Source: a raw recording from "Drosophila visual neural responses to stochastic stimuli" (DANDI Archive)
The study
The authors change ion channel expression in single neuron types of the Drosophila motion-detection circuit and ask how the timing of each input affects the speed tuning of the direction-selective T4 and T5 cells. Mi1 is an excitatory medulla input to T4 (light edges).

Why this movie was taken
It is one of many recordings of Mi1 in control and manipulated flies, not chosen for what it shows. This female expresses a dominant-negative Shaker potassium channel in Mi1. One panel shows two-photon fluorescence (930 nm) of GCaMP6f in Mi1 in the living optic lobe, brighter when calcium rises. The session used visual stimuli, but what was shown during this clip is not stored. The clip is raw frames 8189-8968 of 11368, four averaged per frame, about 0.31 s apart, 0 to 59.69 s; times assume 13 Hz (the series header says 3 Hz, taken to be an error). Averaging hides faster changes. Frames appear already motion-corrected, with possible jumps and black margins; 22 raw frames were moved back. Contrast is fixed, with 1 px smoothing; bleaching is not corrected. Horizontal stripes or uniform flicker are probably stray stimulus light. Scale and orientation are unknown, and no structures are labelled.

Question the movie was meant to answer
How does calcium in Mi1 neurons vary over time during visual stimulation when their Shaker channel function is disrupted?

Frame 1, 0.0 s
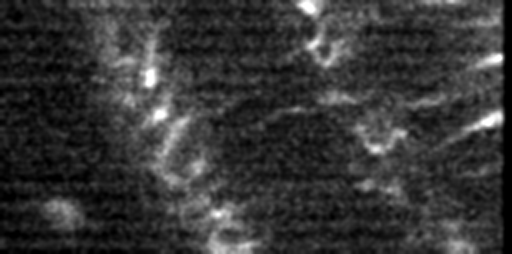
Mi1 neurons repeat once per column across the medulla, so each samples roughly one point of the fly's view. From other work, they bear dendrites in M1 and M5 and send axons to M9/10 (PMC5991427), where their acetylcholine excites T4. When light brightens, L1 releases less inhibitory glutamate, Mi1 depolarises in a graded way and calcium enters; yet Mi1 still responds when it alone loses the glutamate-gated chloride channel, so GABA and other routes contribute (PMC6845231). Shaker normally carries a fast, inactivating potassium current that opposes depolarisation. Dominant-negative subunits join the channel tetramers and disable them, so Mi1 responses might become larger or longer, altering the timing T4 receives. This clip alone, without a control or stimulus record, cannot test that.

Here, GCaMP6f outlines two rows of Mi1 arbors, with cup-shaped tufts and compact swellings repeating along each, probably neighbouring columns cut in two layers. Thin neurites run between the rows, and brighter processes continue past the second row. The isolated faint round patch beyond the first row is probably an out-of-focus cell body, which would make the first row M1, the second M5 and the far processes axons heading for M9/10. Some swellings are much brighter than their neighbours, but a single frame cannot separate high calcium from more indicator or better focus, so resting and active arbors cannot yet be told apart.

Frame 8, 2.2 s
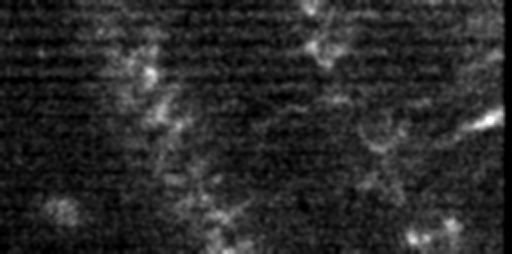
Mi1 arbors in the first row dim over these two seconds, much of it in one abrupt step, so tissue movement in depth is at least as likely as falling calcium. The lower tufts brighten by 0.6 s, then dim unevenly. Between 1.8 and 2.2 s, swellings and tufts all along the row lose about 15 to 45% within a third of a second, while the thick process at the far edge stays bright. Graded Mi1 terminals relaxing as light falls could produce such a shared drop, since returning L1 glutamate would inhibit them all.

The second row shows why caution is needed. One cup-shaped tuft blurs, sharpens at 1.2 s, blurs again and returns as a thin ring, and the connecting neurite fades. Calcium alone would not redraw an arbor, so the plane is probably shifting through it. A pair of swellings lower in that row appears at 0.6 s, vanishes, and returns at 2.2 s, in the very step that dims the first row, which favours refocusing. No rhythm shared by all columns is evident, and no Shaker effect can be inferred.

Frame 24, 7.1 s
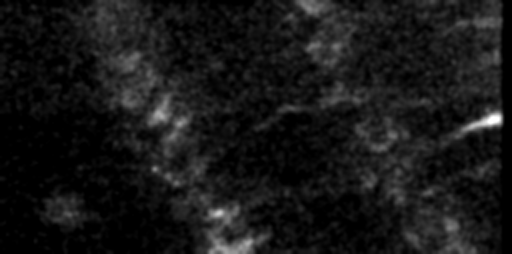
One Mi1 swelling and its smaller partner midway along the first row may undergo brief calcium rises, but they flicker rather than build up steadily. The swelling brightens from 3.7 s to a first high near 5.2 s, loses more than a third by 5.8 s, nearly doubles in one step to its strongest at 6.2 s and loses a third in the next. The swelling just above peaks at 4.9 s, dips at 5.8 s as well and fades by 7.1 s. Repeated short depolarisations could do this.

Depth movement is a serious alternative. The lower second-row pair vanishes by 3.1 s, returns at 4.9 s and again at 6.2 s, in the same step as the first-row flash, while the ring-shaped tuft there is lost at 6.2 s and is back by 7.1 s. A second thick process at the far edge also comes and goes, and its neighbour, though usually bright, varies too. Stripes stop after 2.5 s, and then the whole background, empty tissue included, brightens and darkens from frame to frame, probably because the stimulus has changed. It is dark when the swelling peaks, so stray light does not explain the flash. Without a control, no timing can be attributed to Shaker loss.

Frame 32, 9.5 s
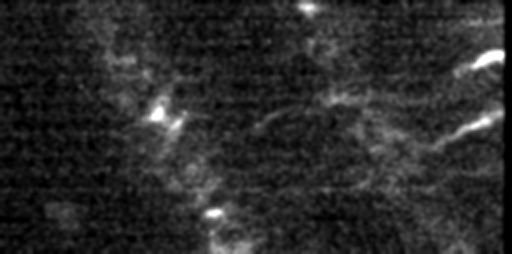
Mi1 columns still change separately, but tissue movement probably explains much of this interval. The swelling pair midway along the first row brightens abruptly at 8.3 s, weakens at 8.6 s and is bright again by 9.2 s, repeating the flicker of 5.2 and 6.2 s. Repeated local calcium entry could do this, but so could arbors passing through focus. A swelling lower in the row fades by 8.0 s and returns from 9.2 s as a compact spot. The lower second-row tufts do the reverse, sharpest at 8.6 s and nearly lost by 9.2 s, which suits a shifting plane.

At the far edge, a second thick process climbs from faint at 8.6 s to very bright at 9.5 s, while its neighbour stays bright and shows along more of its length. That extra length favours refocusing, though a calcium rise in the second process remains possible. Stripes return at 7.7 s and the whole-field flicker stops, so the stimulus has probably switched again after about five seconds. The first row as a whole does not change with that switch, and the stripes are too diffuse to explain the local changes.

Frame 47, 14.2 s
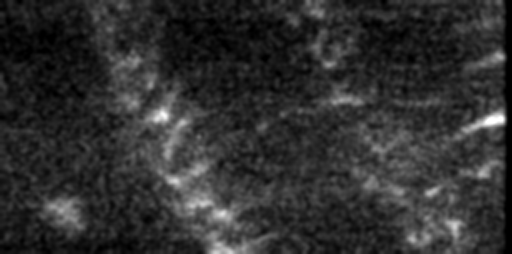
Mi1 calcium shows no clear response shared across columns here; the tissue probably settles at a different depth after about 12 s. Until 11.7 s the first-row swelling pair and the compact spot below it persist, with a dip near 10.5 s. At 12.6 s both weaken, and by 13.5 s the upper swelling and spot are bright again, now joined by thin branches that outline a cup-shaped arbor at 14.2 s. The lower second-row swellings sharpen, a neurite toward the second row reappears and the isolated round patch, probably a cell body, more than triples in brightness from 12.3 s, while the second thick process nearly vanishes. New branches and a cell body appearing as another process is lost suit refocusing better than calcium entry, and that process's repeated swings weaken my earlier calcium alternative for it. The image margin has also closed, so the brain has moved sideways.

Stripes stop at 12.6 s, about five seconds after they began, and whole-field flicker resumes. The swelling doubles at 13.2 s, so it could include graded Mi1 depolarisation to the new stimulus, but coincident movement hides it, and no Shaker effect can be isolated.

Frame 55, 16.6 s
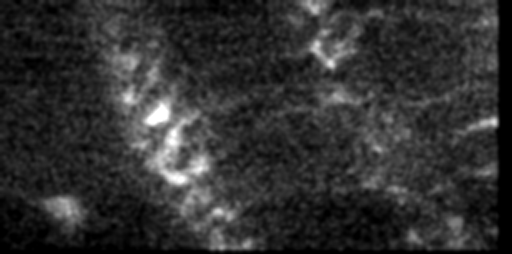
Most first-row Mi1 arbors brighten here, and one midway column could be showing a real calcium rise, although the brain moves at the same moment. Its cup-shaped arbor keeps nearly the same outline while its brightness about doubles from 15.1 to 16.6 s, and the swelling just above, possibly the adjacent column, doubles too, jumping in the last step. Graded depolarisation as L1 inhibition lifts would raise calcium throughout an arbor like this. The change is not confined to one column, however. The tuft just below gains about 80% by 16.3 s and the upper tufts brighten, whereas the compact spot lower down weakens after 15.7 s. The isolated patch, probably a cell body, is half as bright again at 16.3 s as at 15.1 s.

Movement contributes: by 16.3 s the ring-shaped second-row tuft sharpens and the second far-edge process fades as the image margin reopens, so the brain is sliding back sideways. Between 16.3 and 16.6 s that tuft stays similarly sharp while the midway cup and swelling brighten further, which favours calcium for this last step. The slide is still under way, however, so refocusing is at least as likely, and the rise cannot be tied to Shaker loss.

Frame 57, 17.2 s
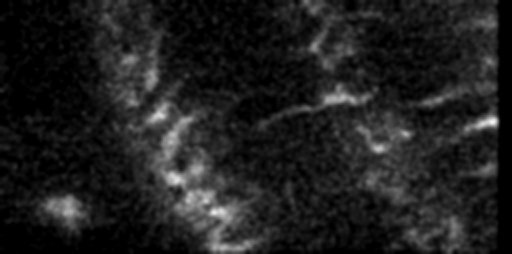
The candidate calcium rise in the first-row Mi1 column is already subsiding, but the plane moves again as it does. The swelling above the cup-shaped arbor falls most sharply by 16.9 s and the cup dims with it, largely keeping its outline until then. That is compatible with L1 inhibition returning and calcium being cleared, and GCaMP6f can decay on this timescale. The tufts lower in the row instead brighten, so the columns still do not share one response.

By 17.2 s the cup's lower rim has broken up. In the second row, the upper tuft loses its outline while a long stretch of connecting neurite and a lower cup-shaped tuft come into view, and the lowest swelling pair flares at 16.9 s and then fades. Refocusing explains such exchanges best. The background also darkens, so fading stray light may contribute; my 16.6 s case for calcium is therefore weaker, and this decline cannot reveal how Shaker loss affects Mi1 decay.

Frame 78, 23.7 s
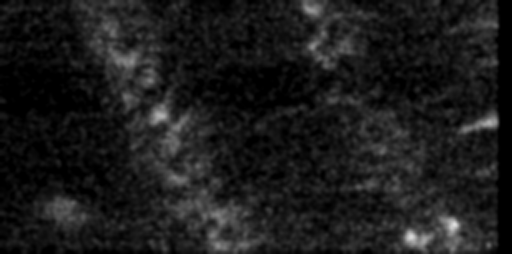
The Mi1 swelling midway along the first row flashes repeatedly rather than holding raised calcium. It is bright in single frames at 19.7, 20.3 and 21.5 s and strongest at 22.8 s, and after each it loses about a quarter to a half within a third of a second. Brief depolarisations with quick calcium clearance are possible, but GCaMP6f would be near its limit. The lowest second-row pair appears at 20.0, 22.2 and 23.7 s, when the swelling is dim, so arbors slipping through the focal plane are likelier.

The smaller partner flashes with it, where the upper limb of the cup-shaped arbor lay at 17.2 s, so it is probably that limb's tip rather than a separate swelling as I implied. The rest of the cup has faded by 19.4 s and only partly returns, and the probable cell body loses more than half its brightness by 21.5 s, which suits a slow drift in depth. Stripes run from 18.2 to 22.5 s without a shared Mi1 rise. As they give way to whole-field flicker at 22.8 s, the swelling, compact spot and probable cell body brighten together; shared depolarisation could contribute, but a change of depth is as likely. No Shaker effect on decay can be read.

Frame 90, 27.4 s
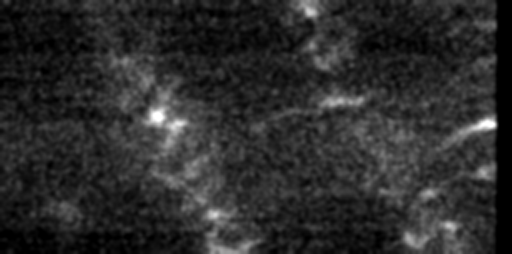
Brain movement probably drives most of this interval, and here it looks rhythmic. The lowest second-row Mi1 swellings are clear at 23.7, 24.9, 26.2 and 27.4 s, about every 1.2 s, and lost at 24.3, 25.5 and 26.8 s. Muscle contraction or haemolymph pumping could rock the tissue like this, though a faster beat sampled three times a second could mimic the interval. The repeated exchange makes refocusing more likely than the brief calcium rises I allowed for that pair at 2.2 s. The flare of the compact first-row spot and the cup below it at 24.3 s, gone by 24.6 s as a tuft higher in the second row softens, fits the same explanation.

The final step is more interesting. The midway first-row swelling flashes at 25.8 s, then climbs through 27.1 s, while the lowest pair is still lost, and far exceeds its 26.2 s brightness by 27.4 s, when the pair is back. The nearby cup limb, the compact spot and a connecting neurite also brighten. Calcium entering one depolarised Mi1 could fill both arbor and neurite, but I cannot trace that neurite into the swelling, and its sharper outline could reflect another focal shift.

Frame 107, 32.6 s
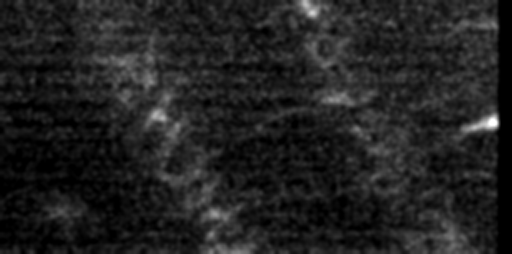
Neighbouring first-row Mi1 columns peak at different times, which could reflect separate visual inputs but largely repeats a focus pattern seen before. After 27.4 s the midway swelling dims, then it and its limb tip stay fairly bright from 28.9 to 30.8 s except for a dip at 30.2 s. In that frame the compact spot and the cup below it peak and the limb is blurred. The lowest second-row pair is sharp at 27.4, 28.9 and 30.8 s and lost at 30.2 s, as it was during the spot's 24.3 s flare. The plane is therefore probably returning to the same depths, which weakens my calcium reading of 27.4 s.

The midway swelling may still hold some calcium, since it stays raised through frames with and without the pair; in other work Mi1 calcium can show a plateau during a five-second flash (PMC6845231). The lower cup instead dips, nearly doubles in the single step to 30.2 s and falls again by 30.8 s, which suits refocusing better than graded depolarisation. Stripes run from 27.7 s without a rise shared by the row. By 32.6 s the midway cup is faintly outlined and its swelling is dimmer, although the plane has shifted again.

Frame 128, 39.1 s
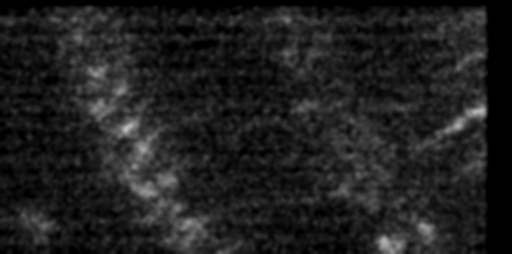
The midway first-row Mi1 swelling brightens strongly but briefly before brain movement takes over. It doubles between 33.8 and 34.2 s, is still bright at 34.5 s and is back down by 35.1 s, with its limb tip, while the tuft above and the lowest cup hardly change. Stripes gave way to whole-field flicker over a second earlier, so a local light step lifting L1 inhibition could cause this. A branch above the swelling also appears at 34.5 s, however, so refocusing remains possible.

The familiar exchange follows. The lowest second-row pair is sharp at 35.7 s, lost at 36.6 and 36.9 s and strong at 39.1 s, while a ring-shaped tuft higher in that row is clear at 36.6 s, when the midway swelling peaks again. That pairing favours depth movement for the second peak.

After stripes return near 38 s, the whole imaged field is displaced at 39.1 s: both Mi1 rows, the isolated patch and the far-edge process move together. Part may be the motion correction itself. The midway cup's rim and several tufts above are brighter there. Shared depolarisation could contribute, but the movement makes refocusing likelier. Any Shaker effect remains unreadable.

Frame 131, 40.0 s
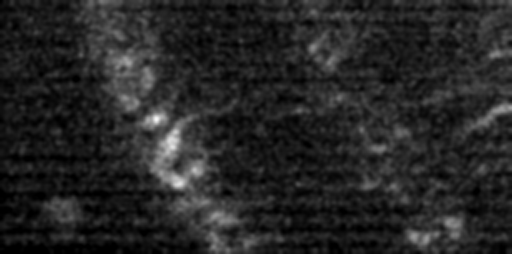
Brain movement continues, and the displacement seen at 39.1 s largely reverses by 40.0 s as both Mi1 rows and the far-edge process shift together. The rows also change depth: the lowest second-row pair blurs at 39.4 s, is nearly lost at 39.7 s and returns at 40.0 s, when a ring-shaped tuft higher in that row sharpens.

The plane now reveals useful anatomy. A thin neurite runs into the upper limb of the midway cup, clearly at 39.4 and 40.0 s, so that Mi1 probably sends its axon from this limb toward the second row. I could not trace this at 27.4 s. The swelling above stays separate and peaks at 39.7 s while the cup is smeared, which suits a neighbouring column.

By 40.0 s the cup's limb and lower rim are brighter than at 39.4 s against a darker background. Graded depolarisation could raise calcium through this arbor, but refocusing is at least as likely, and no Shaker effect can be read.

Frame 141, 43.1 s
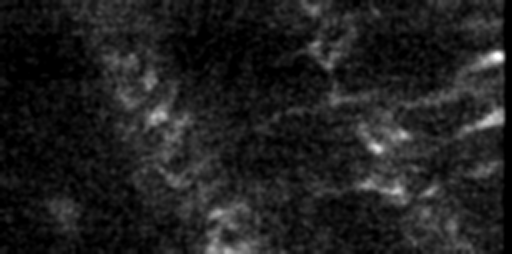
The midway first-row Mi1 probably changes brightness mainly through focus again, although falling calcium may contribute to its later fade. Its cup dims at 40.3 s, peaks at 40.9 s and weakens by 41.5 s, in step with the loss, return and loss of the lowest second-row pair. At its peak it is about as bright as at 16.6 s, with much the same outline, and again this comes soon after the brain has slid sideways; that recurrence weakens my calcium reading of 16.6 s. The fade continues to 43.1 s, when the limb and rim remain as a faint outline while the swelling above dims less. Returning L1 inhibition could lower calcium in this one column, but the second-row cups and far-edge processes become clearer meanwhile, so the plane has moved too. Stripes stop at 43.1 s. Shaker's effect on decay stays hidden.

The new depth shows the wiring better. At 43.1 s a neurite runs from between the rows past the second row toward the far edge, with a short stalk apparently joining it to the upper tuft. Mi1 bears side arbors on a through-running axon at M5, so this supports the second row being M5, though overlapping cells could mimic the junction.

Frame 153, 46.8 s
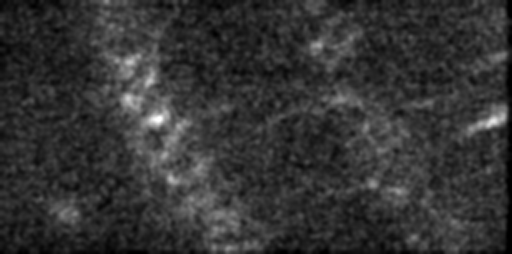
The swelling midway along the first row, probably in the column next to the midway cup, may undergo a brief calcium rise. It brightens from 43.1 s, is strongest at 44.3 s and fades through 46.2 s. Stripes have just given way to whole-field flicker, so graded depolarisation under low L1 inhibition, then calcium clearance, could produce this. However, the lower far-edge process also strengthens by 44.3 s, narrows by 44.9 s and weakens by 46.2 s, while the lower second-row cups blur from 43.7 s. Tissue moving in depth could therefore explain both the rise and the fall.

By 46.8 s that swelling and several tufts above it rebrighten together, hinting at input shared by neighbouring Mi1 columns. Their sharper outlines favour refocusing, and the brighter background suggests added stray light. The fading second-row cups show no matching response, so neither a network-wide calcium rise nor a Shaker effect on its decay can be read.

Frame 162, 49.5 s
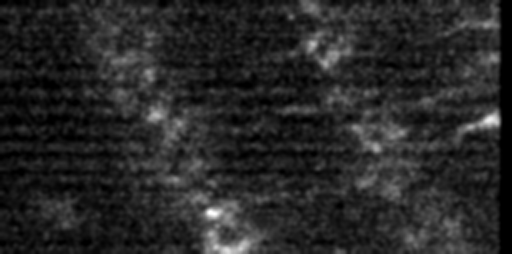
Several first-row Mi1 columns may undergo a brief calcium rise, peaking in sequence, although a sideways shift of the brain precedes it and refocusing shapes the ending. Tufts above the midway swelling brighten by more than half in one step to 47.7 s; the swelling then doubles from its 47.4 s dip, peaking at 48.0 to 48.3 s with the neighbouring cup's limb tip. A light edge crossing neighbouring points of the fly's view could lift L1 inhibition from these columns in turn. The tufts fade over about a second and the swelling over slightly longer, smoothly and in a similar compact shape, unlike the single-frame flashes near 20 s, which favours calcium. But the image margin reopens between 46.8 and 47.7 s, as it did at 16.6 s, and the tufts and limb change outline even over the rise.

The swelling dims through 49.5 s although stripes have returned by 48.3 s and persist, so fading stray light does not explain its fall. Calcium clearance or adaptation could, but the lower spot and cup strengthen as second-row cups sharpen from 49.2 s, repeating the exchange seen at 24.3 and 30.2 s. The later lower-column peak is therefore probably not the sequence continuing, and the decay cannot be used to judge Shaker loss.

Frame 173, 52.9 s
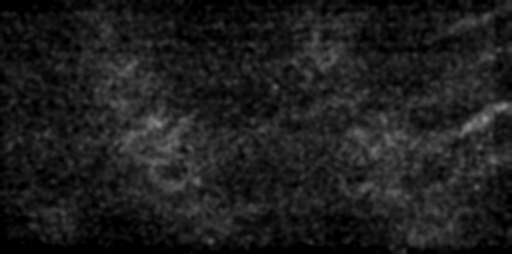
Tissue movement in depth probably drives most of this interval. At 50.2 s the midway first-row swelling flares with the cup beside it, then fades by 50.8 s. A brief depolarisation and calcium clearance could be that fast, but the upper far-edge process flares too while lower second-row cups blur, so refocusing is likelier. A second-row cup then sharpens by 50.8 s as the first row weakens, continuing the exchange.

The flare shows a ring whose two sides rise toward the swelling and the limb tip. The swelling may therefore belong to the same Mi1 arbor, so I may have been wrong to assign it to a neighbouring column. Another cup lies below, faintly outlined from 51.1 s, and is more likely the next column.

By 52.9 s both rows dim and blur with the far-edge process, and the margins shift. This points to a larger displacement, blurred further by averaging, rather than calcium falling everywhere; response decay and any Shaker effect stay unreadable.

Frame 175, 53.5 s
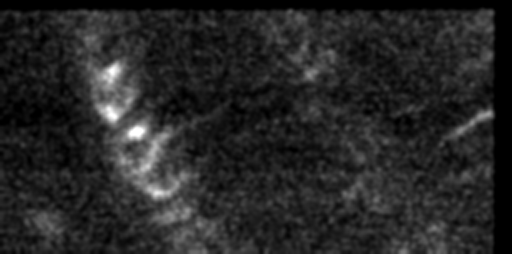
Brain movement probably explains most of the first row's abrupt recovery, with the Mi1 arbors returning to focus within a third of a second as the image margins jump. The second-row cups stay diffuse, so this is not a calcium rise shared along whole cells.

This depth separates the columns well. At 53.2 s a neurite leads from near the lower cup's limb toward the second row; by 53.5 s it is lost and another meets the midway cup's limb. This suits one axon per column, as Mi1's repeating layout predicts. The midway swelling caps its ring and a dark gap divides it from the tuft above, supporting my 52.9 s reassignment to the midway arbor.

That upper tuft brightens strongly at both ends between 53.2 and 53.5 s while largely keeping its ring outline. Graded depolarisation as L1 inhibition lifts could contribute, but the exchange of neurites shows the plane is still moving, so no response timing or Shaker effect can be read.

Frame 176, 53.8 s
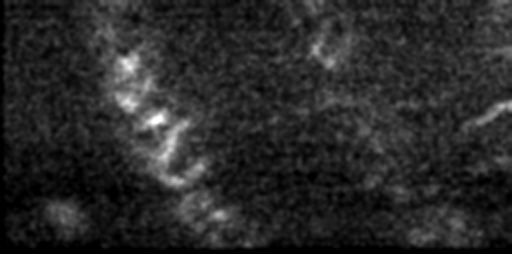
Brain movement continues as a jump of the whole imaged field, with both Mi1 rows, the isolated patch and the far-edge process displaced together. The opposite margins are now exposed, so motion correction probably adds to the step. Depth changes too: an upper second-row tuft sharpens into a ring, a compact spot appears below the lower first-row cup, and the neurite meeting the midway limb is lost.

The tuft above the midway swelling dims at both ends within a third of a second, while the swelling stays bright and the limb sharpens. Calcium clearance in one column could contribute, but the fall coincides with refocusing, which weakens the depolarisation I allowed at 53.5 s.

The limb now runs down almost into the lower cup's rim as the midway ring's other side fades. It may therefore belong to the lower Mi1, or two neighbouring arbors abut there, so my column assignment is less secure. No Shaker effect can be read.

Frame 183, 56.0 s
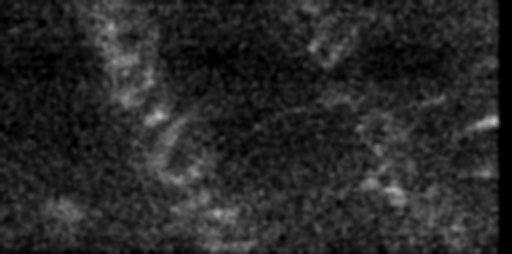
Mi1 axons come into the plane over this interval, while the first-row arbors fade gradually, probably mostly because the tissue keeps drifting. The margin beside the far-edge process widens steadily from 54.8 s, and lower second-row arbors appear as the upper first-row tufts soften. By 55.7 s a thin neurite runs from between the rows past the second row, then forks toward the far edge. Such a through-running process supports the second row being M5, as I suggested at 43.1 s, although the fork could be two overlapping axons.

The midway swelling stays bright through 55.7 s while the limb breaks up and returns, then dims by 56.0 s. Calcium clearance could contribute to that last step, but the far-edge process and several tufts weaken too, so it is not specific to one column. At 56.0 s the limb curves continuously into the lower cup with the swelling outside, so my 52.9 s assignment of both to one arbor looks less likely. Shaker's effect remains unreadable.

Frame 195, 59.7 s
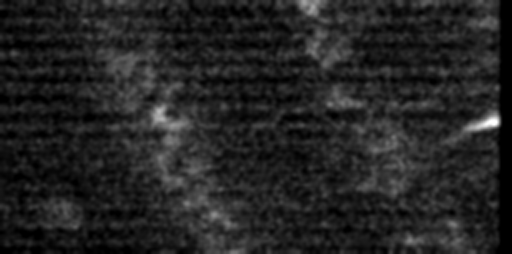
Mi1 calcium still shows no clear shared response, and tissue movement probably dominates to the end. The midway first-row swelling is bright at 57.2, 58.5 and 59.7 s but dim at 59.1 s, when stimulus-light stripes also weaken. Light could drive this by lifting L1 inhibition, but stripes are already strong at 57.8 s while the swelling is dimmer. At 59.1 s the upper second-row tuft sharpens and the margin shifts, so refocusing is likelier. The upper first-row tufts fade after 57.2 s despite returning stripes.

Second-row tufts sharpen into rings at 57.2 s as an upper far-edge process appears; it is lost by 58.5 s. A neurite passing that row bends toward this process, and the lower one tapers back toward the row, so both are probably Mi1 axons continuing deeper. The lower process is still bright, but about a fifth dimmer than at the start, as bleaching or a change of depth could make it.

Stripes have now recurred about every ten seconds, each time for about five, alternating with whole-field flicker, so the stimulus probably alternated too. The Mi1 arbors as a whole do not follow that cycle. Candidate calcium rises were confounded by movement, so Shaker's effect on Mi1 timing cannot be judged.

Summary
Mi1 neurons repeat once per medulla column. From other work, brightening lifts L1's glutamatergic inhibition, with GABA and other routes contributing (PMC6845231); Mi1 depolarises in a graded way, calcium enters, and its acetylcholine excites T4. Shaker's fast potassium current normally opposes that depolarisation.

Here Mi1 arbors lie in two rows, probably M1 near a blurred cell body and then M5, with axons continuing toward M9/10. Stray light alternated between stripes and whole-field flicker about every five seconds, a ten-second cycle that probably follows the stimulus. The Mi1 arbors as a whole did not follow it. The midway swelling flashed often, usually for under a second. The midway cup about doubled by 16.6 s and did so again by 40.9 s, each time soon after the brain slid sideways, and much of the first row brightened with it. Better candidates for calcium are the swelling alone at 34.2-34.5 s and the upper tufts then swelling at 47.7-48.3 s, which faded smoothly; movement is not excluded for either.

Brain movement dominated otherwise. The lower first-row cup and spot flared at 24.3, 30.2 and 49.5 s as other arbors left focus, and the whole field shifted at 39.1 s and around 53-54 s. Most structures, the lower far-edge process included, ended dimmer than they began.

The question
The movie answers only a small part. Mi1 fluorescence varied over fractions of a second to a few seconds, but most changes came with refocusing or displacement. The 16.6 s frame is weaker evidence for calcium than it looks, because the tuft below and the probable cell body had brightened too and the 40.9 s frame repeats the change. In a control fly's recording, Mi1 arbors brightened together every ten seconds, with an amplitude about 60% of their mean; here that cycle is about 4%, not distinguishable from noise. Another recording from this same fly does show it, at about 22%, so its absence here cannot be blamed on Shaker loss; movement, focal plane or where the stimulus fell on the eye could explain it. Without stimulus times, matched planes and averaging fine enough for fast responses, Shaker's effect on Mi1 timing cannot be judged.

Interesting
1. Mi1 arbors form cups or rings around a dark centre (16.6, 49.5 s). The centre may hold partner terminals. The shape is fairly certain, its contents a guess. Co-labelling L1 and R7/R8 in image stacks would test this.

2. The lowest second-row pair came into focus about every 1.2 to 1.3 s for much of 18-33 s. A rhythmic muscle or haemolymph pump may rock the brain, though a faster beat sampled three times a second could appear this way. Recurrence is likely, its cause unknown. Filming the proboscis and legs while imaging volumes with a calcium-insensitive red marker would separate movement from calcium.

3. First-row arbors brightened as a group around sideways brain shifts (16.6, 39-41, 47.7 and 53.5 s). The shift probably brings M1 into focus; a change in the fly's behavioural state that moves the brain and also raises Mi1 calcium is speculative. A ratio to the red marker during such shifts, compared between control and dominant-negative flies, would distinguish these.

